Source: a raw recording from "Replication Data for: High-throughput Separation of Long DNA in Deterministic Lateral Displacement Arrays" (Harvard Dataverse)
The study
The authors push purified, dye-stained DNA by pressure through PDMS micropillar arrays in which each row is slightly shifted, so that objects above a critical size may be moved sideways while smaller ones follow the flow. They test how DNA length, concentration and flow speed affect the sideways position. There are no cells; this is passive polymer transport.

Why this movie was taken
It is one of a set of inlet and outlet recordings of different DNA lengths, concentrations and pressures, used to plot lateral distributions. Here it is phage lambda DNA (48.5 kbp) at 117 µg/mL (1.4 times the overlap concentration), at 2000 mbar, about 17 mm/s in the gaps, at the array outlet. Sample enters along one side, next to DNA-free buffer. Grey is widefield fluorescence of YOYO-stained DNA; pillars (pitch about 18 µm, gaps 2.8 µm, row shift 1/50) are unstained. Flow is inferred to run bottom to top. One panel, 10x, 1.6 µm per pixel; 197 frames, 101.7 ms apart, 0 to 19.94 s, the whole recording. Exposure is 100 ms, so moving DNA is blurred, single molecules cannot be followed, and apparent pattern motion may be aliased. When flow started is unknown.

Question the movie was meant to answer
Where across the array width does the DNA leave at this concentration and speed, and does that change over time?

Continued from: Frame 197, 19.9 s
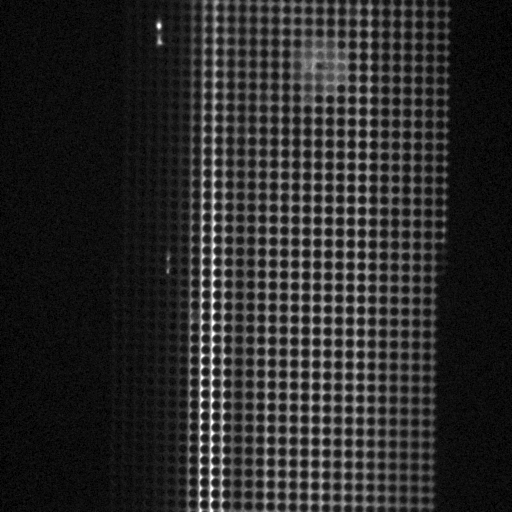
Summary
Pressure drives YOYO-stained lambda DNA through rows of pillars, each shifted by one fiftieth of the pitch. Stiff objects above the critical size should be bumped along the tilted columns, and smaller ones should follow the flow. Lambda coils are soft and overlapping here, so they can stretch and entangle, and their effective size is not fixed. Over 20 s, DNA leaves as a broad plateau reaching the sample-side wall, bounded on the other side by a DNA-rich border of about three lanes, roughly 1.7 times as bright as the plateau. The border keeps its position but not its load, which varies by about 10% and loses memory within about half a second: it is poorest near 0.4, 7.7, 10.0 and 17.4–17.9 s, heaviest, in two lanes, at 12.4–12.5 s, and shifts partly one column inward at 17.4 s. Some changes come with matching gain or loss in neighbouring lanes (10.0–10.3, 11.4, 19.8 s), which suggests sideways exchange upstream; most, as at 2.4 and 12.9 s, do not, so DNA also arrives unevenly. Every pattern reaches the downstream half later than the upstream half, which confirms bottom-to-top flow at roughly 5–9 mm/s averaged along the columns. DNA caught on pillars barely changes, apart from a pair of spots that appears at 10.3 s. The glow in the plateau is probably a fixed flaw of the device.

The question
DNA leaves across roughly three quarters of the array, from the sample-side wall inward, with its densest exit at the far border of that stream and only faint signal beyond. The 0.0, 2.7, 10.5, 15.5 and 19.9 s frames all show this, and neither total signal nor border position trends over 20 s. The distribution within it changes over tenths of a second, as shown by 10.0 against 10.3 s and by 17.4 s. The movie answers this clearly for outlet position and change over 20 s, but only partly for sorting. The inlet is not shown, so displacement cannot be measured. Other outlet recordings help: dilute DNA exits in a band far from the sample-side wall at 10 mbar but beside that wall at 500 mbar, which suggests that the dim region is the buffer side. At this concentration the exit is centred nearer the sample side at 100 mbar, broad without a dense border at 500 mbar, and bordered as here at 2000 mbar. Brightness is not calibrated to concentration.

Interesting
First, the border repeatedly loses and regains load, sometimes exchanging DNA with its neighbours (10.0–10.3 s). Elastic stress could do this; lambda DNA at about four times overlap shows elastic concentration fluctuations in other micropillar arrays (PMC10893274). But lanes of dilute DNA at 500 mbar also vary by about 10–20%, so overlap is not needed for such fluctuations, and uneven supply or clumps could dominate. I am confident of the fluctuation but not of the cause. Filtered sample, steady dilute controls at 2000 mbar, and a tracer dye marking the interface would test it.

Second, single lanes become enriched for a frame or so inside the plateau (3.7, 5.3 s), and one column in the DNA-poor region lights up repeatedly (16.3, 17.4, 19.0 s). These may be bunches or clumps held to one column. The event is clear, its nature uncertain. Millisecond exposures upstream, or filtering the sample, could tell clumps from flow bursts.

Third, the paired spots caught at 10.3 s move about 4–5 µm downstream by 19.9 s, partly in sudden steps near 12.8, 15.7 and 16.1 s, and the lower one changes shape. This looks like a caught clump slipping or stretching along the flow. I am confident of the movement, less of its cause. Higher magnification, and stopping or reversing flow to look for recoil, would test it.

